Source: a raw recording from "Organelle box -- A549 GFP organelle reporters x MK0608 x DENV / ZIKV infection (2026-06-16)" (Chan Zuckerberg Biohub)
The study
Live A549 human lung adenocarcinoma cells, each well with one GFP organelle marker and one mCherry virus reporter, are imaged with or without dengue or Zika virus, and with MK-0608 (an inhibitor of viral genome replication) or DMSO vehicle.

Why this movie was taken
It is one of 16 fields of the Zika plus 30 uM MK-0608 arm with this marker; uninfected and DMSO wells are for comparison. Fields of one well may overlap and are not independent replicates. Top left: GFP-TOMM20 (mitochondrial outer membrane), a maximum projection that may not span the cells' depth. Top right: label-free phase, one plane. Bottom left: mCherry pAL17, a ZIKV translocation sensor; from general knowledge, such sensors are anchored in the endoplasmic reticulum and enter the nucleus once cut by the viral protease. Bottom right: merge, GFP green, mCherry magenta. Spinning-disk confocal, 0.353 µm per pixel, gamma 0.7, fixed contrast; bright parts can saturate. Four frames, 0, 6, 12 and 18 h after the first; filming began a few hours after virus addition, dose not given. Cells can move, divide or detach unseen between frames. No bleaching, drift or focus correction was added.

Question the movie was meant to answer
In Zika-exposed, MK-0608-treated cells, do the sensor's distribution and the mitochondria change over 18 h, and in which cells?

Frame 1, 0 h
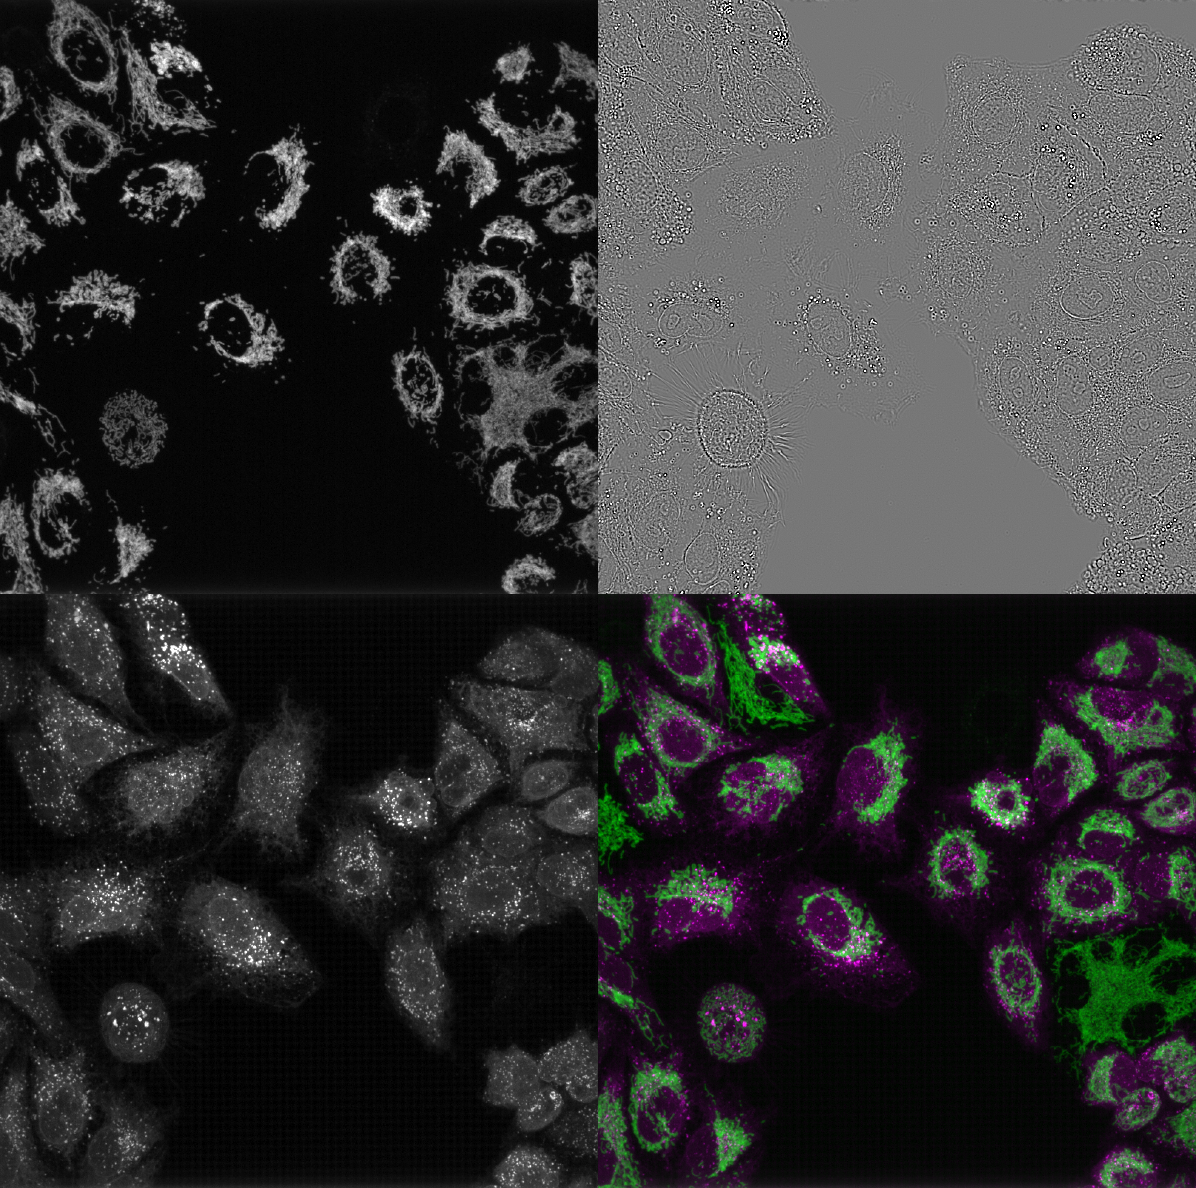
These A549 lung epithelial cells are set up to report whether Zika virus is making active protease. Normally the incoming RNA genome is translated at the ER, NS2B-NS3 protease cuts the viral polyprotein, and the polymerase NS5 copies the genome, multiplying the templates for more protease. MK-0608, a nucleoside analogue, should block that copying, leaving little protease to cut the ER-anchored sensor and send mCherry into nuclei. TOMM20 shows whether the mitochondria change alongside.

A few hours after virus addition, the cells look healthy, spread in two islands that a few thinly spread cells already almost join, with open substrate on either side of that bridge. Most hold tubular mitochondrial networks around or to one side of the nucleus. One rounded cell, tethered by retraction fibres and with short mitochondria scattered throughout, is probably in mitosis, so its sensor pattern cannot be read as translocation.

The sensor is hazy through the cytoplasm, with bright puncta that may be lysosomes or aggregates. Many nuclei already carry diffuse signal, some about as bright as the cytoplasm around them. Uninfected wells start with the same haze, puncta and dim nuclear signal, so this is the sensor's baseline, from uncut sensor above or below the nucleus or a little background cleavage, and only a later rise would be informative. A large cell with several nucleus-shaped voids, probably multinucleate, and an elongated cell in the opposite island have TOMM20 but almost no sensor, so they cannot report infection.

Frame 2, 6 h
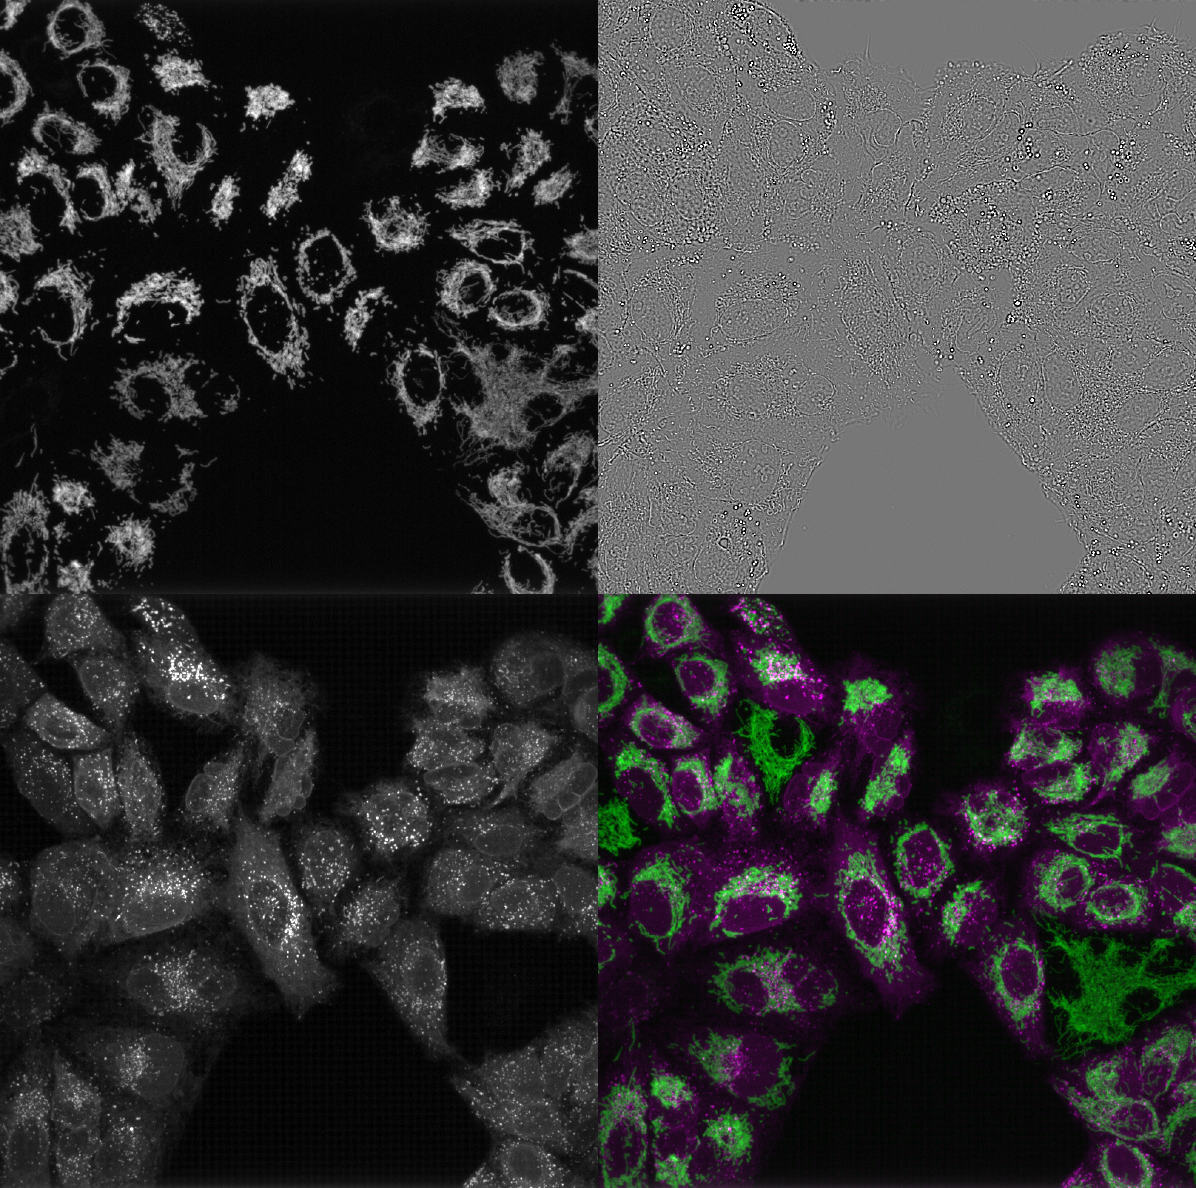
The A549 cells keep growing and migrating without clear signs of Zika protease activity. Cells from both islands have met across the middle, where the label-free view shows a continuous sheet, leaving open substrate only at two edges of the field. Division probably contributes: two smaller cells sit side by side where one large cell with a ring of mitochondria had been, though six hours between frames hides the event. The rounded cell is gone from its place. A spread cell nearby with two apparent nuclei could be its product, but that link is a guess.

The sensor still fills the cytoplasm, with diffuse signal over nuclei that has not clearly risen above it. Thin rims around several nuclei fit intact sensor in the nuclear envelope, which is continuous with the ER. In a few cells these rims outline lobed or subdivided nuclei while the sensor is still uncut; uninfected wells contain such nuclei too, so the lobes need no virus. Mitochondria remain mostly tubular, some gathered beside the nucleus, without widespread fragmentation. One cell at the edge of the sheet is an exception, with dot-like mitochondria and a dark nucleus, so fragmentation here can occur without sensor cleavage. The overall picture fits MK-0608 limiting replication, but also cells that were never infected, or too early a time: vehicle-treated Zika cells have not clearly responded yet either. The multinucleate cell and its sensor-poor counterpart, now rounder, remain uninformative.

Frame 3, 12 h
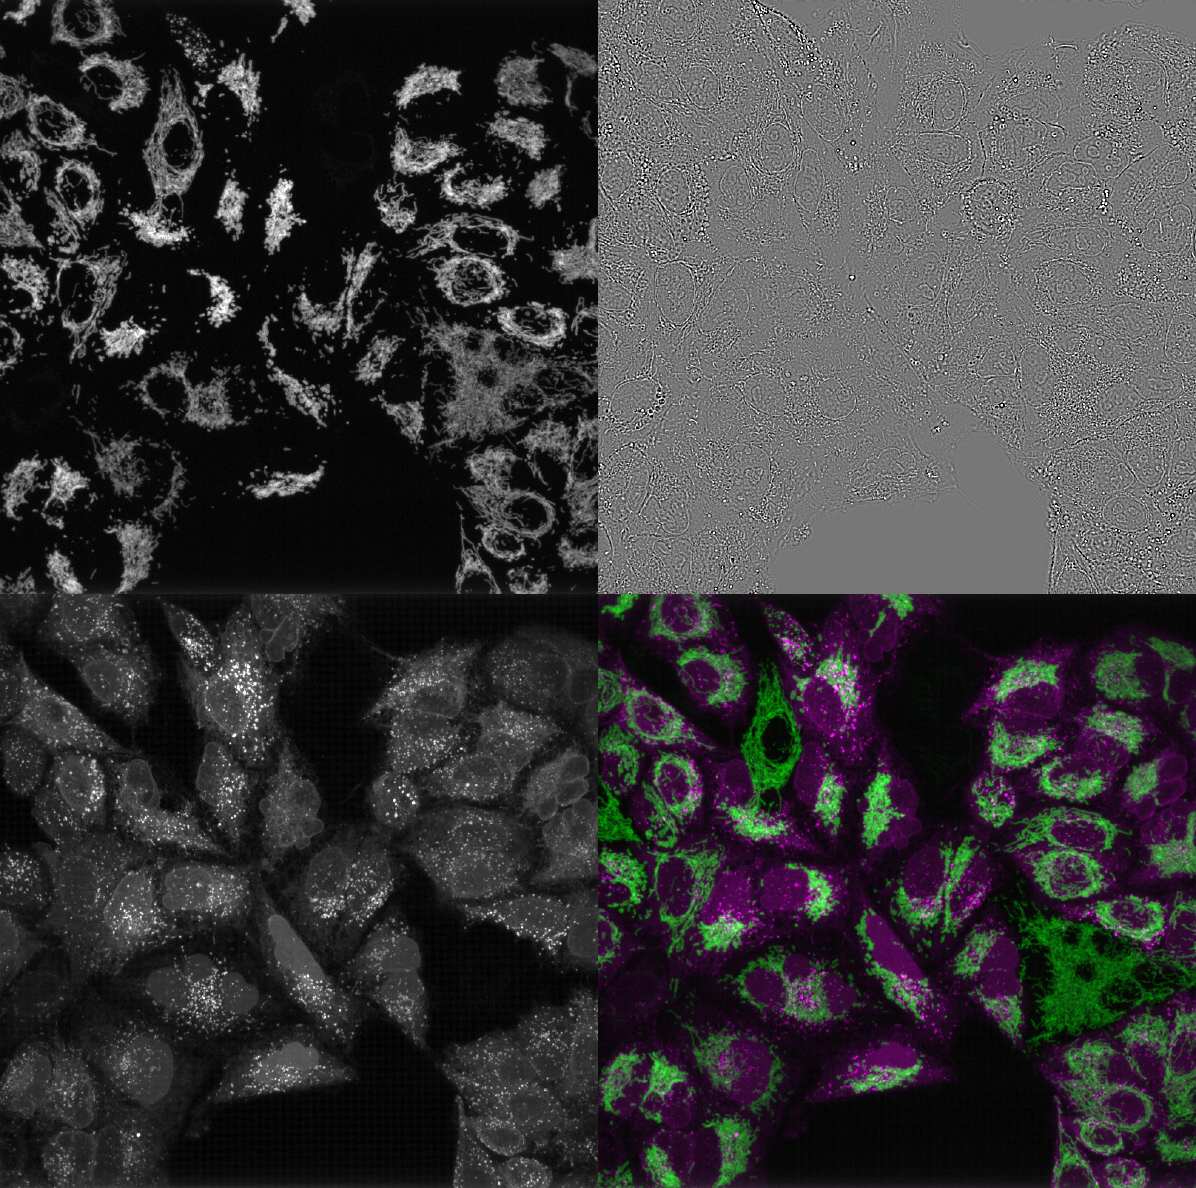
Some A549 cells now give the first readable sign of Zika protease activity: sensor signal in their nuclei has risen above the surrounding cytoplasm. The clearest are an elongated cell in the middle and a spread cell at the edge of the gap, with nuclei roughly four to five times as bright as the cytoplasm beside them. The binucleate cell and its large neighbour, both traceable from 6 h, have nuclei about twice as bright as before, while their cytoplasm has not brightened to match. NS2B-NS3 is probably releasing mCherry in these cells, perhaps from translated input genomes or replication escaping MK-0608. Cell flattening or background cleavage is a poor explanation, because cells in uninfected wells, with or without drug, show no comparable rise by this age. In vehicle-treated Zika cells many nuclei are already bright at this time, so the few responders here fit a drug that slows or limits the virus without abolishing it.

In the two clearest cells, mitochondria lie to one side of the nucleus as short rods. Zika can fragment mitochondria in other cells (PMC7785723), but the same shape occurs here without a clear nuclear rise, and A549 cells often carry short, swollen mitochondria in ordinary culture (PMC7993880), so the link is tentative. Most right-hand cells keep tubular networks and hazy sensor, with rims at some nuclei. The sensor-poor cells remain tubular but uninformative. Migrating cells continue to fill the remaining gaps, halving the open substrate since 6 h.

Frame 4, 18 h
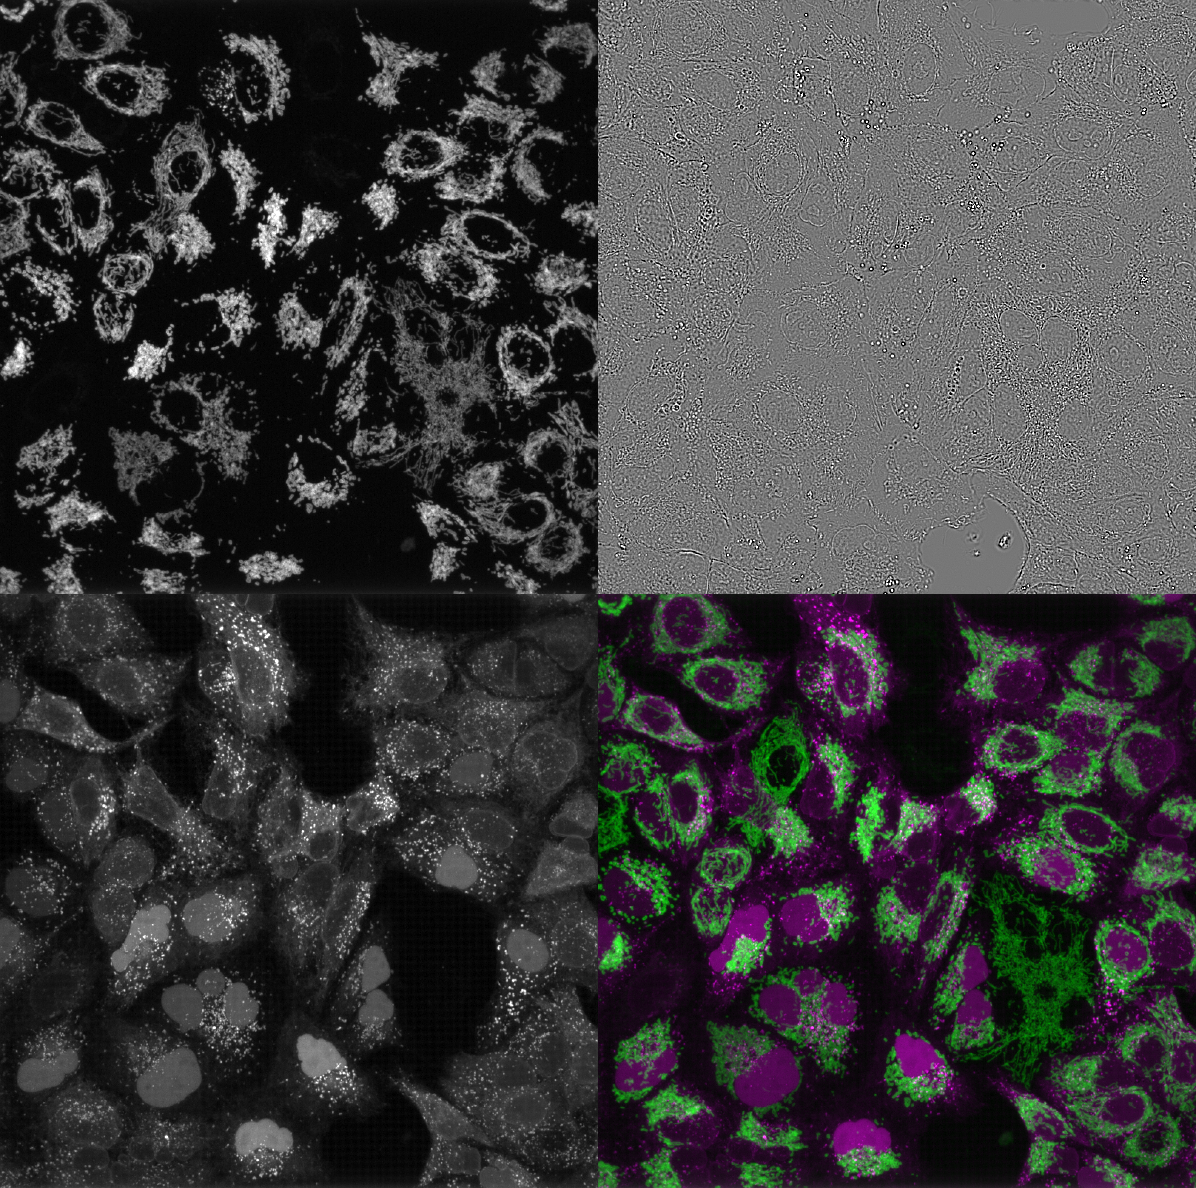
Zika protease is now very probably cutting the sensor in about a dozen A549 cells, despite MK-0608. In a cluster from the left to the lower middle, and in a few right-hand cells, nuclei stand out brightly, in most of them three to ten times above their dim cytoplasm. The binucleate cell and its large neighbour have both progressed: their nuclei are now at least three times as bright as at 6 h, while their cytoplasm has dimmed below its 6 h level. Flattening cannot move signal this way, and background cleavage is unlikely because uninfected wells of the same age, with or without drug, have no such nuclei. In vehicle-treated Zika cells most nuclei are bright by now, so the drug has probably reduced or delayed the response. What remains could be genome replication escaping the drug in some cells, or slow accumulation of mCherry cut by protease from input genomes; this movie cannot separate the two.

Many strongly nuclear cells have short, separate mitochondria beside the nucleus, but the link remains loose. The binucleate cell already had short rods before its nuclei brightened, and its large neighbour keeps a dense, connected network beside a bright nucleus. Some hazy-sensor cells have compact, short mitochondria too, and one right-hand cell with a bright nucleus keeps a perinuclear ring. Other cells retain cytoplasmic sensor and nuclear rims. The sensor-poor multinucleate cell stays tubular. The epithelium has nearly closed the lower gap, so the virus has not stopped these cells spreading.

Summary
Zika makes its own protease, NS2B-NS3, on the ER. It can cut the ER-anchored sensor and free mCherry to enter nuclei, while MK-0608 should limit protease by blocking genome copying. At 0 h and 6 h, A549 cells held hazy cytoplasmic sensor with some signal over nuclei, but no clear nuclear rise; uninfected cells look the same. Some nuclei had thin rims, as expected for intact sensor in the nuclear envelope. At 12 h, nuclear signal exceeded cytoplasmic signal in a few cells. By 18 h, about a dozen cells, mostly from the left to the lower middle with a few on the right, had bright nuclei and dim cytoplasm, best explained by sensor cleavage. Other cells kept cytoplasmic sensor. Mitochondria stayed largely tubular in many cells, while many strongly nuclear cells held short mitochondria beside the nucleus. Meanwhile the epithelium spread and migrated, probably with some division: the islands had joined by 6 h, and open substrate fell from about 17% of the field to 1%. No widespread cell loss was evident.

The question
Yes for the sensor, in a subset of cells: its distribution changes in a few cells at 12 h and clearly at 18 h. In the binucleate cell and its large neighbour, followed from 6 h, nuclear signal rose at least threefold while cytoplasmic signal fell. Three uninfected fields, two with drug and one without, show no such nuclei over 18 h, so virus is the likely cause. In a vehicle-treated Zika field, many nuclei were bright by 12 h and most by 18 h, so MK-0608 probably delayed or reduced the response without abolishing it; a second treated field also responded partially. These are single wells with few fields, so the size of the effect is uncertain. In other work the same compound inhibits Zika RNA replication, which begins about 10 to 12 h after infection in Vero cells (PMC4862633).

Mitochondrial change is less certain. Short mitochondria are common in nuclear-sensor cells, but also occur without nuclear sensor, including one cell with dot-like mitochondria and a dark nucleus at 6 h. The large neighbour keeps a connected network, and another bright-nucleus cell keeps a perinuclear ring. Field-wide shortening was slight here, and connected networks shrank more clearly in the vehicle-treated Zika field. A549 cells often have short, swollen mitochondria in ordinary culture (PMC7993880). Most other cells cannot be followed confidently across six-hour gaps, and sensor-poor cells cannot report protease.

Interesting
1. Responding cells cluster from the left to the lower middle at 18 h. This could reflect related cells inheriting infection, local virus spread, or uneven sensor expression or drug exposure. The clustering is moderately clear, its cause unknown. Frequent imaging with lineage tracking, viral RNA staining and neutralising antibody would help.

2. Several bright nuclei at 18 h look lobed or indented, with mitochondria and sensor puncta beside them; the binucleate cell shows a third, smaller nucleus-like body, already present at 12 h. In other work, Zika builds replication compartments against the nucleus (PMC13517270), which might press on it. But lobed nuclei appear here from 6 h without nuclear sensor, and in uninfected wells, so much of the lobing is probably ordinary for these cells, perhaps from abnormal division. Confidence in a viral link is low. Scoring nuclear shape in matched wells with DNA, lamin and double-stranded RNA staining would test whether infection adds to it.

3. Bright sensor puncta persist in the cytoplasm of cells whose diffuse sensor has become nuclear. Uninfected cells have the same puncta, so they do not depend on virus. They may be a lysosomal or aggregated pool that protease cannot release, since some red fluorescent proteins, cut from their fusion partners, accumulate in lysosomes (PMC10085801). Persistence is fairly clear, identity uncertain. LAMP1 co-staining and blots for cut and uncut sensor would test this.

